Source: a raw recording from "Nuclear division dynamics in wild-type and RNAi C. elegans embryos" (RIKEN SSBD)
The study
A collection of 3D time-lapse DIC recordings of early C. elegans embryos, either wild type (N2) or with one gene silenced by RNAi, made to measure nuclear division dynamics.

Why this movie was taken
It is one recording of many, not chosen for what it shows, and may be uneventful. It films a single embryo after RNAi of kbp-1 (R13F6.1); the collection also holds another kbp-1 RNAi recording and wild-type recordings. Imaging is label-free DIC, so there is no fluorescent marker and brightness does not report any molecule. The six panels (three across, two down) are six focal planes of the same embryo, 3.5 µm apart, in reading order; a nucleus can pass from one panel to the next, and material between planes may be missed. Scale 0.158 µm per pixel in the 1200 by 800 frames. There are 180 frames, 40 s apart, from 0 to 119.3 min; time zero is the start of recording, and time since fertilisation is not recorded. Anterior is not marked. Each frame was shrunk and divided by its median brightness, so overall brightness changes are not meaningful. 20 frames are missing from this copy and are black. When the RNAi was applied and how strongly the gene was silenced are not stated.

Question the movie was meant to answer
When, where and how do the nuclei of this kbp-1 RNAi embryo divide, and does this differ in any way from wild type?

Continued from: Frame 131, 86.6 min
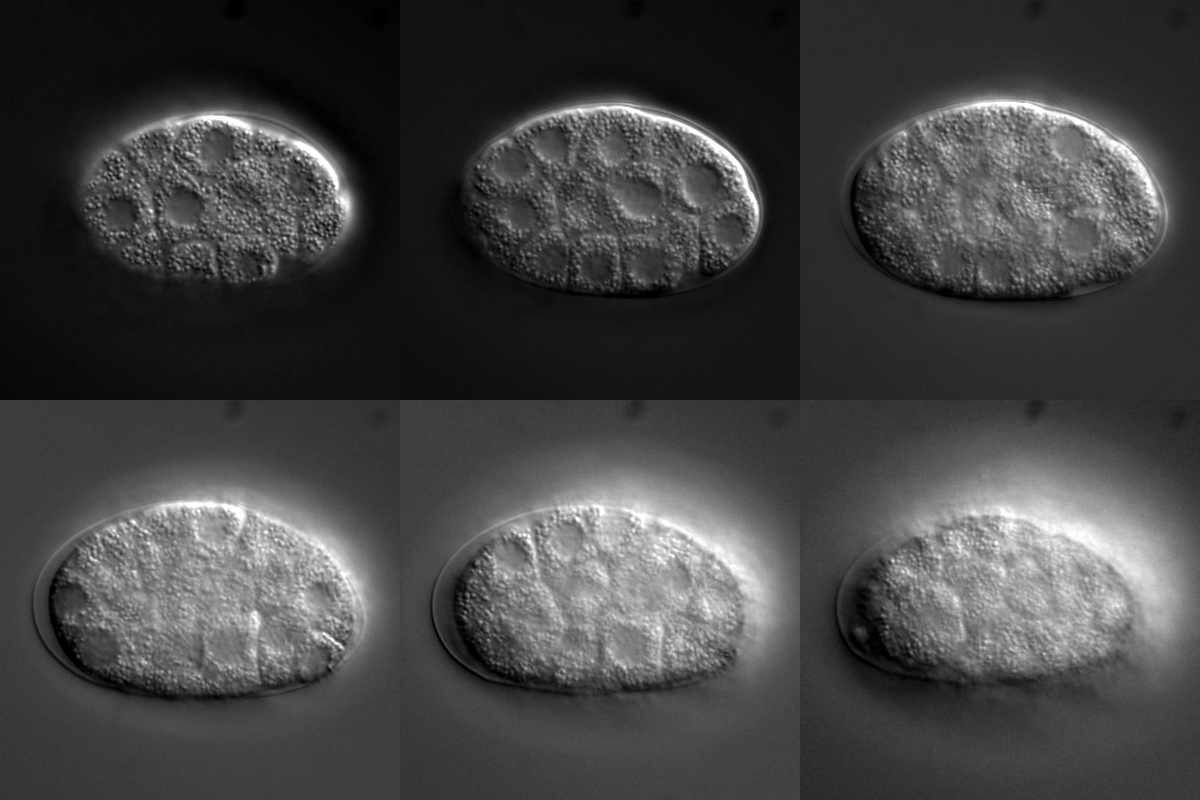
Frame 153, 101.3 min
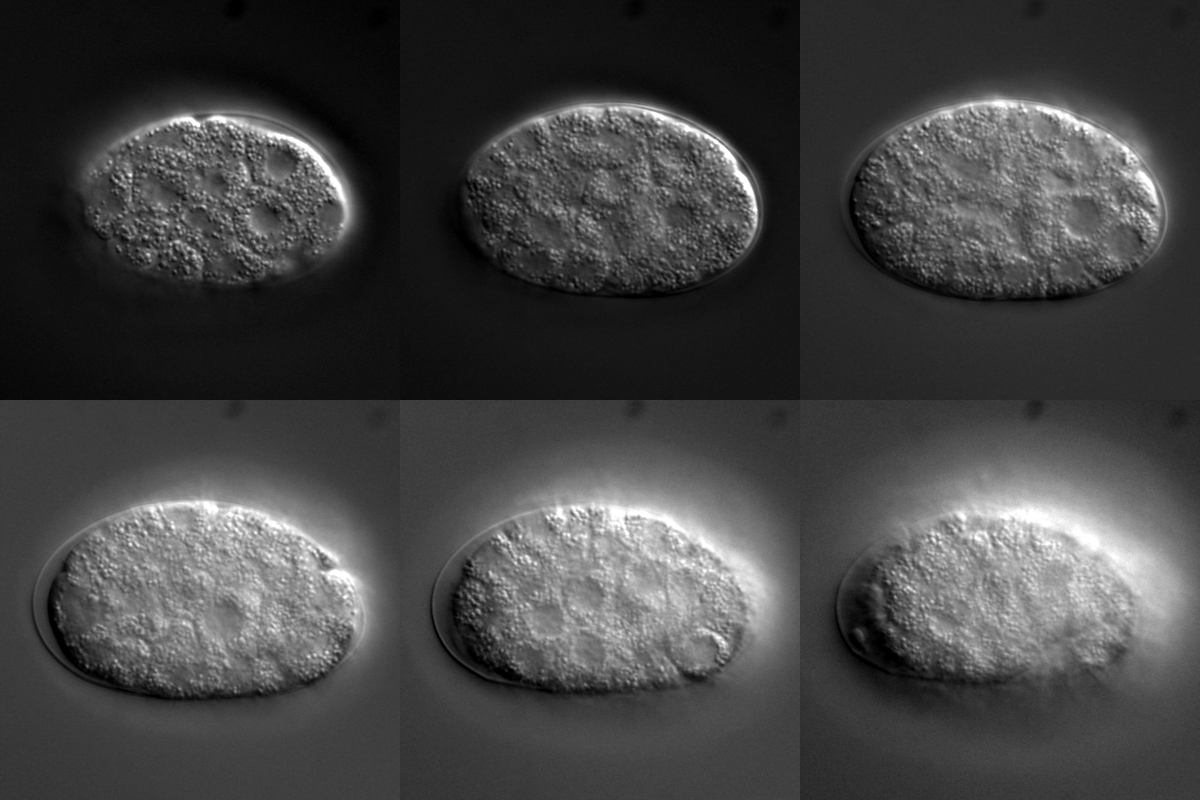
The C and AB lineages have divided in turn while the two probable E daughters stay in interphase and sink inward, the start of gastrulation. Ca and Cp keep sharp nuclei until about 91 min and lose them together by 92.0 min. Clefts cut the dorsal posterior surface at 92.6 min, and small new discs re-form there by 95 to 96 min, so the posterior nuclei now in the shallowest plane are probably their daughters.

Most superficial AB nuclei stay sharp until 94.0 min, fade over 96.6 to 98.6 min, and leave irregular or elongated clear zones by 101.3 min, probably taking AB from 16 to 32 cells. This cycle is clearly longer, about 28 min since the previous mitotic entry against about 17 min before; wild-type cycles also lengthen here.

Two ventral nuclei, probably Ea and Ep, persist as sharp discs throughout. Ea's moves about 5 µm dorsally, from one plane to the next, and Ep's about 4 µm, while the embryo's outline stays still. In wild type these are the first cells to ingress, at 26 cells, with a cycle stretched to about 42 min (PMC4152275). Closure of neighbours beneath them is not resolved. The small posterior ventral cell, probably P4, rounds up. No bridge or fragmented nucleus is evident, but crowding limits that test.

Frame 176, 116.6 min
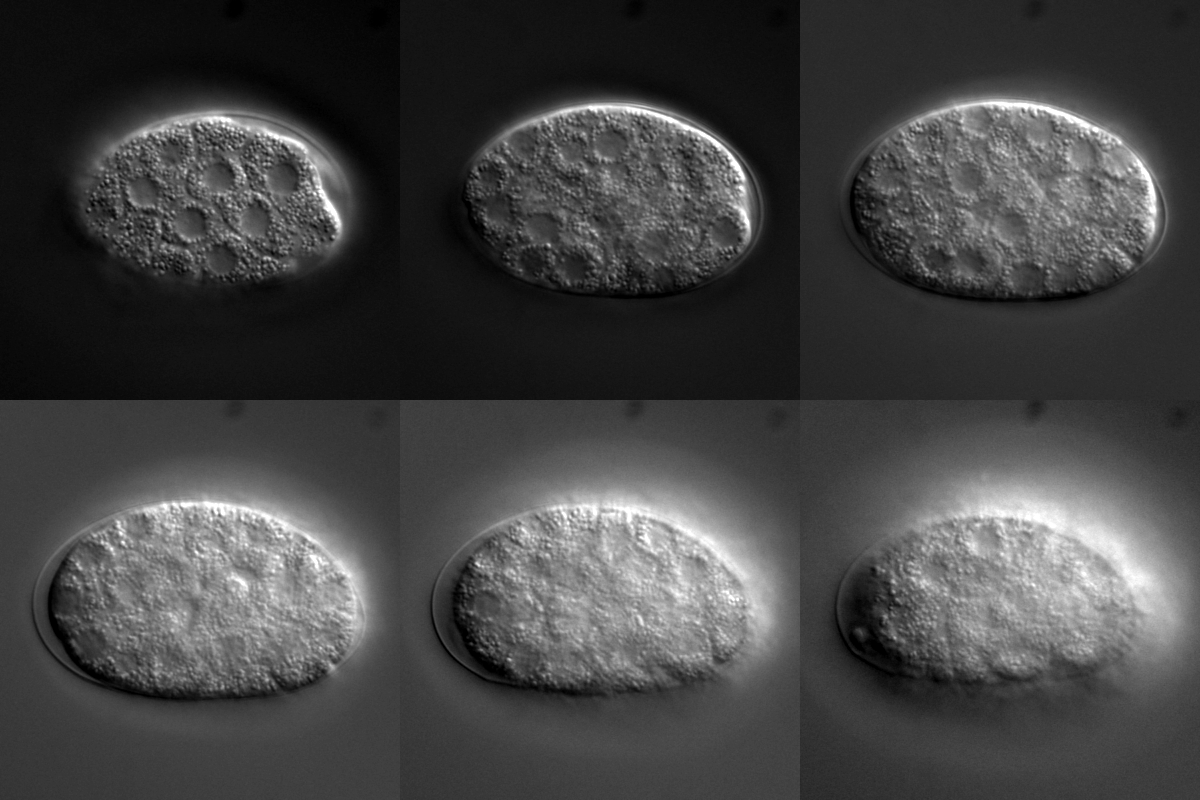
The AB lineage has completed its division, probably reaching 32 AB cells, and the two probable E daughters have entered mitosis inside the embryo. The irregular clear zones of 101.3 min round up into small discs by 104.0 to 106.6 min, then sharpen into a near-even array in the three shallower planes by 114.0 to 116.6 min. These nuclei measure about 5–6 µm, continuing the size reduction as cells divide without growing.

A large posterior nucleus, which can be followed back as probable Ep, persists until about 108 min and fades by 110 min; its likely sister Ea fades a little earlier. E divided near 63 min, so their cycle lasted about 45 min, close to the 42 min of wild type (PMC4152275). This late, paired mitosis supports the E identity and the inward movement seen before. D, at the posterior pole, loses its nucleus near 109 to 111 min, and a smaller disc at the posterior edge by 111.3 min may belong to a daughter.

The posterior notch deepening from 114.0 min could be furrowing, mitotic rounding or rearrangement. Deep central nuclei, probably MS or E descendants, blur by 116.6 min, through mitosis or sinking. The resolved AB daughters have single, similar nuclei, without evident bridges or fragments. This argues against strong kinetochore failure, but not against mild aneuploidy or weak silencing.

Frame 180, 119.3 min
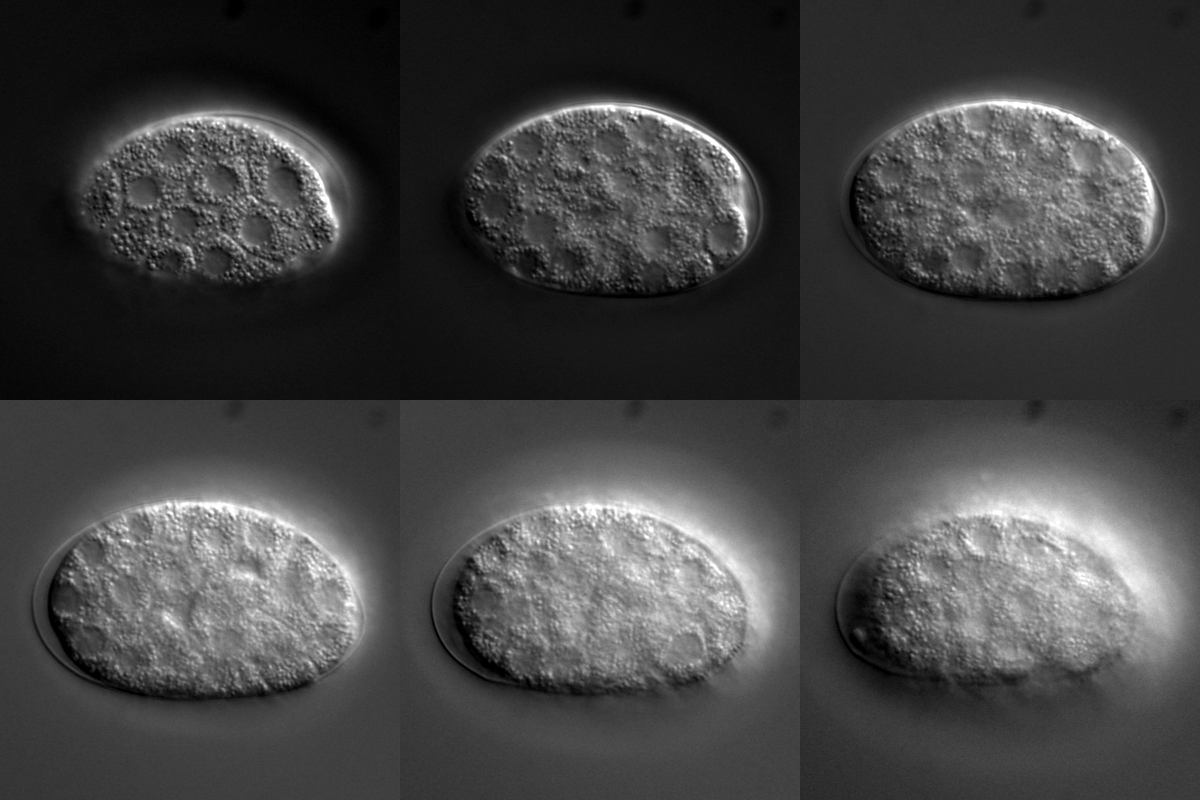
The AB cells mostly remain in interphase, while posterior cells settle and the deep interior rearranges. The posterior notch in the shallowest plane fades gradually and is gone by 119.3 min, while a small dip remains one plane deeper. With no clear new partition there, mitotic rounding or local rearrangement now looks more likely than furrowing. A posterior ventral nucleus, about 6 µm across and probably of P4 or a D daughter, sharpens in the fifth plane, through either envelope regrowth or movement into focus.

In the fourth plane, oblique borders and refractile gaps appear between central cells from about 118 min, probably where MS or E descendants round up, divide or rearrange. One central-dorsal nucleus fades from the third plane by 119.3 min, perhaps by sinking or early mitosis.

The recording ends with repeated divisions in recognisable wild-type order and no evident bridges or fragmented nuclei. This kbp-1 RNAi embryo therefore shows no clear division defect, although weak silencing, mild aneuploidy and small timing differences from wild type cannot be excluded.

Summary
The zygote's polarity produces cells with different cell-cycle clocks, and each mitosis must couple chromosomes to microtubules through kinetochores that include KBP-1. The pronuclei approached each other at 0 min, met at 0.7, then centred and rotated; a spindle replaced them by about 5.3. Cytokinesis at 8.7 min gave a larger AB. AB and then P1 divided (about 22.7 and 26.0 min), forming the four-cell rhombus. ABa and ABp followed near 38.7, then EMS by 42.7 and P2 by 45.3, reaching eight cells. AB descendants re-entered mitosis near 52, 69 and 97 min. MS and E divided around 63 min, C by 68, and P3 near 72.6, giving a small P4 and a larger D. The MS daughters entered mitosis near 84 min and the C daughters near 92. The probable E daughters stayed in interphase, moved 4–5 µm inward between about 85 and 100 min, and entered mitosis only near 107–110, as at wild-type gastrulation. By 116.6 min the AB lineage had probably reached 32 cells. Nuclei shrank from about 7–9 µm at four cells to 5–6 µm, and adhesion probably reclosed the clefts after mitosis. The embryo was still in interphase across most of its surface at 119.3 min, when recording ended.

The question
The movie answers this partly. It shows when and where the nuclei divide: AB before P1 (20.0–26.0 min), AB daughters before EMS and P2 (35–45), then AB, MS/E, C and P3 in sequence (52–73). Two wild-type recordings match the early steps: about 10 min from the first complete partition to AB's envelope breakdown, 14–15 min more to that of ABa and ABp (15–16 here), and AB's nucleus re-forming beside the partition. The first spindle lengthens no earlier than theirs. The MS daughters' cycle (about 22 min from division to mitotic entry) and the E daughters' (about 45 min) are close to published wild-type values of 22–24 and 42 min (PMC4152275). Single, rounded daughter nuclei at 26.7, 50.0, 62.0 and 86.6 min, without evident bridges or fragments, argue against severe segregation failure. How chromosomes moved is not resolved: DIC hides lagging chromatin, spindle poles were only seen as blurred zones every 40 s, and late identities are probable. Weak silencing and dispensable KBP-1 cannot be distinguished.

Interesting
1. AB mitotic entries came about 16–17 min apart, then about 28 min apart before the last round, while the E daughters took about 45 min. In wild type, AB cycle length follows cell size only in part (PMC4309120), and WEE-1.1 stretches the E daughters' cycle (PMC4152275). I am fairly sure of the delays but not their cause here. Measuring cycle phases with histone and PCNA reporters, with and without wee-1.1 or checkpoint genes, would test it.

2. Cells rolled together around the long axis at 44–46 min, shifting ABpl's nucleus 7–8 µm, while the probable polar body stayed put. P2's division, cortical flow or slide compression could drive this. I am moderately sure of rotation. Membrane-labelled, uncompressed embryos, with P2 division delayed by laser, would separate these causes.

3. ABp bowed into EMS at 30.7–32.7 min, and EMS's nucleus travelled ventrally with the contact, keeping about 4 µm from it. This could reveal unequal tension or pressure between neighbouring lineages. The bowing is clear; the mechanics are a guess, since the nucleus was already recentring. Myosin imaging and laser cutting of each cortex would test it.

